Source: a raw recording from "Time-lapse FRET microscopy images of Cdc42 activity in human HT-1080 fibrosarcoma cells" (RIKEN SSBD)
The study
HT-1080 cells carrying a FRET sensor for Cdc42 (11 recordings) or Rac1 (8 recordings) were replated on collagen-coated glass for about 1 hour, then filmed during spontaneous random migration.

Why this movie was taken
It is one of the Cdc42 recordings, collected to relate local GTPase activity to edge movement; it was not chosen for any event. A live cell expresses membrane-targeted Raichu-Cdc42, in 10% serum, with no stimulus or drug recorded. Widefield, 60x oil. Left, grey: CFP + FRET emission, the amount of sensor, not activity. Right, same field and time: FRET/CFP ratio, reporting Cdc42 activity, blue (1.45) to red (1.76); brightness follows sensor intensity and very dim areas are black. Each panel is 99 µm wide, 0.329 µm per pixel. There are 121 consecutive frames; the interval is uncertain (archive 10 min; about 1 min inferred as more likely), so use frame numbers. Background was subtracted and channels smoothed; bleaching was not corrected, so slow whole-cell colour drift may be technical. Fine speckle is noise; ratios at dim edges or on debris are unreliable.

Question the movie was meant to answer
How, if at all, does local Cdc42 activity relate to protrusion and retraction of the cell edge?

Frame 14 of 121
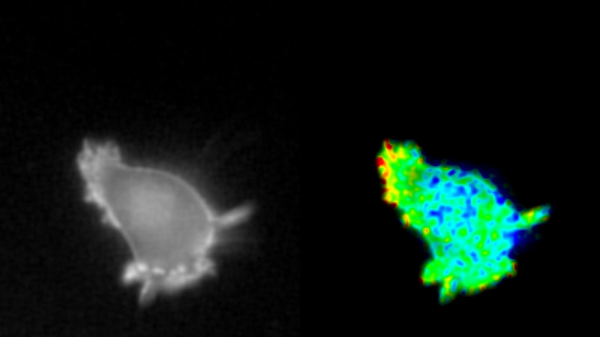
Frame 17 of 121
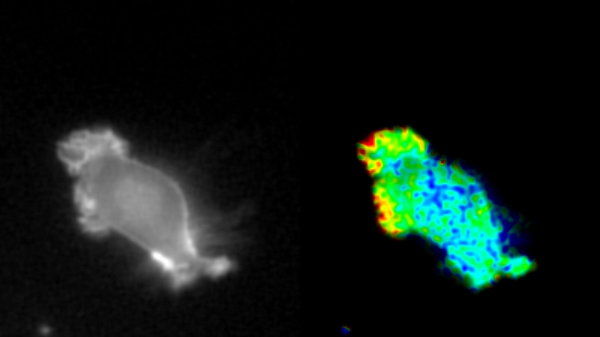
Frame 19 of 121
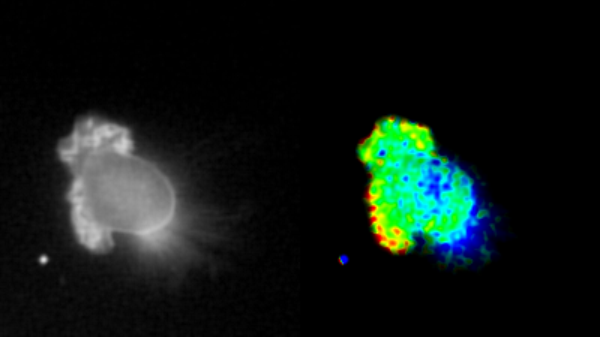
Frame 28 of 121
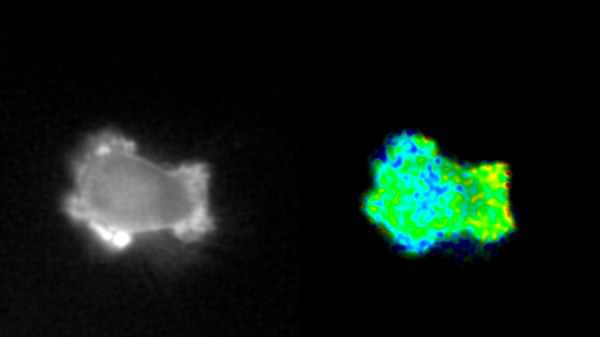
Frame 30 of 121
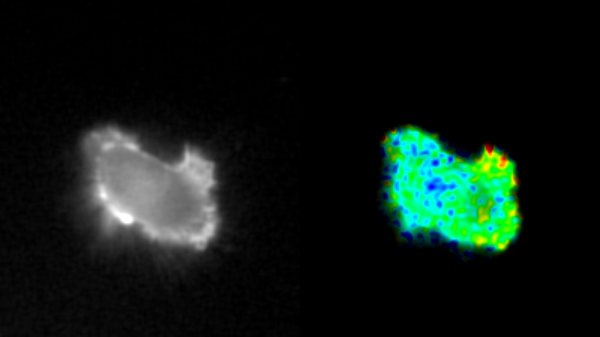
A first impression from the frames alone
One location is reused as a front at least five times and stays nearly in place. Seen: the upper corner is active and protrusive around frames 11-19, 40-44, 53-57, 71-83 and 107-121, with a brief extra episode at 95-96. Between episodes it becomes a quiet point, corner or narrow process but is rarely fully withdrawn. By eye, from about frame 38 its tip stays within roughly 10-15 µm in the field while other fronts appear and vanish around the cell. The notes describe tethered tips becoming fronts, but not the repeated return to one site or its fixed position. Inference: the site may carry a memory, such as persistent adhesions, a local collagen feature, or an internal axis set by nucleus and centrosome. The intervals are too irregular and few to call an oscillation.

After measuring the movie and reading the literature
A near-stationary cell corner is repeatedly reactivated
In one of four filmed cancer cells, one corner stayed nearly in place while the cell body swung towards and away from it and switched back on as an active front six times, but weak tests found no more revisiting than chance choice of fronts would give, and the cause is untested.

In one of four filmed fibrosarcoma cells, an upper corner keeps returning as a front. The test that would decide why, imaging adhesions and collagen, cannot be run on these data, and the reader's proposed refutation test went against special reuse.

What is seen is solid. Cdc42-sensor ratio at the up-left extreme rose more than 0.05 above the cell mean in six bouts (frames 10-19, 39-42, 52-57, 72-85, 91-97, 107-121) and fell to or below the mean in between. After frame 38, 6 of 6 bouts (the last counted as two) lay within 10 um of one place; no direction in the other three cells exceeded 4. The number of bouts is ordinary; their co-location is what stands out, in one cell and at a site chosen by eye. Across the whole movie the corner creeps 27-29 um.

The reader missed the body. It swings towards the corner (nearest at frames 21, 55, 98) and away (37, 72) along one axis. The corner moves only 0.41-0.47 as far as the body, whereas the opposite end moves 1.05-1.17 as far. The corner is active while the body approaches (r 0.54). I favour a tethered end that is rear in one half of the swing and front in the other. But it is about as steady relative to the body as relative to the glass, so an internal axis remains possible, and its creep would require renewed attachments.

Memory is not required. In substrate coordinates no place was revisited more than random fronts predict (at most 5 visits against a null near 6; also), and the directional peak becomes marginal once pole-swapping is allowed (p 0.04-0.17). These tests are weak: a forced reused site reached only 6-7 visits. Part of the fixity is a cell whose centroid wandered 3.4 um after frame 38, less than the tip.

Could the processing make it? A left-leaning dipole in three of four movies, probably optical, may exaggerate the mean preference but not switch one tip on and off. Extreme-point tracking can join separate knobs, but was applied equally to all directions. Widefield cannot tell whether the knob is flat or raised.

The source paper, in the passages read, has no reused site. The nearest known result I opened is shuttling over self-conditioned ground, followed by pole-to-pole migration on microlanes. What remains new is a description of one cell. Paxillin imaging or uniform micropatterns would decide.

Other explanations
1. Chance front choice in an elongated, slow cell (about 25%). For: visits within 6 um in substrate coordinates were at most 5 anywhere and 3-4 at the NW site, against null mean maxima of 5.6-6.0 (random rotation p 0.98-1.00; 180-deg flips p 1.00); pairwise event returns p 0.62-0.94; with pole-flips allowed radius p 0.04, ratio 0.078, gained area 0.17; bout number is ordinary. Against: under random rotation ratio (p 0.03-0.05) and radius (p <0.002) peak at 137-147 deg, and 6 of 6 late bouts share one place. The visit test is weak: a forced reused site reached only 6-7.

2. Internal axis or clock (about 15%). For: the corner is equally steady relative to the body; body return at lag 34. Against: post hoc, three cycles, no common period in the other cells, irregular tip bouts.

3. Substrate memory, local collagen or deposited footprint (about 7%). Not testable here; creep argues against one fixed spot.

4. Artefact (about 3%). A left-leaning edge-ratio dipole (0.02-0.03, pointing 169 to -152 deg) in 3 of 4 movies may inflate mean left/NW preference but cannot switch one tip between -0.035 and +0.127. Stage drift would move tip and body equally.

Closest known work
Nearest opened: PMC8257581. MDCK and Caco2 cells shuttle on fibronectin tracks and prefer visited ground through deposited footprints. Same: back-and-forth movement reusing ground, slowly advancing turning points. Differs: whole-cell runs over hours on tracks, epithelial cells, no fixed corner, no GTPase sensor.
PMC7153896 (opened): quasi-periodic pole-to-pole migration of MDA-MB-231 on microlanes. Same: repeated repolarization to former ends. Differs: ends imposed by the pattern.
PMC4669460 (opened): source; same cells and sensor, not treated in the parts read.
PMC10881163 (abstract only): fibroblasts make transient fronts and abrupt tail retractions; no reused site mentioned.
PMC3914813 (abstract only): lamellipodia repeatedly form and retract in all directions; one can take over the lead.
PMC7614879 (abstract only): retraction fibres as memory of interphase shape through mitosis.
PMC13741952 (abstract only): growth memory at old cell ends in fission yeast.
Left as new: only the description, in one unpatterned cell, of a half-carried corner whose Cdc42 activity returns as the body swings back.

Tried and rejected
Rejected: absolutely fixed corner (27-29 um creep; about equally steady in body coordinates); excess front reuse by visit count (weak tests); unusual number of bouts; static channel offset as cause of bouts; common oscillation across cells.
Limits: site and periodicity were chosen after seeing the movie, and neighbouring directions are not independent. Ratios were decoded from display colour, clipped at 1.45-1.76 and averaged over 6 um; widefield projection cannot say whether the knob is flat or raised. Following an extreme point can join different knobs into one 'tip', but the same rule was applied to every direction and cell. Hot thresholds in other movies were scaled to their colour ranges. A check failed partway and was rerun; a check output was cut and cell06 completed in a check. Searches in checks found no match.

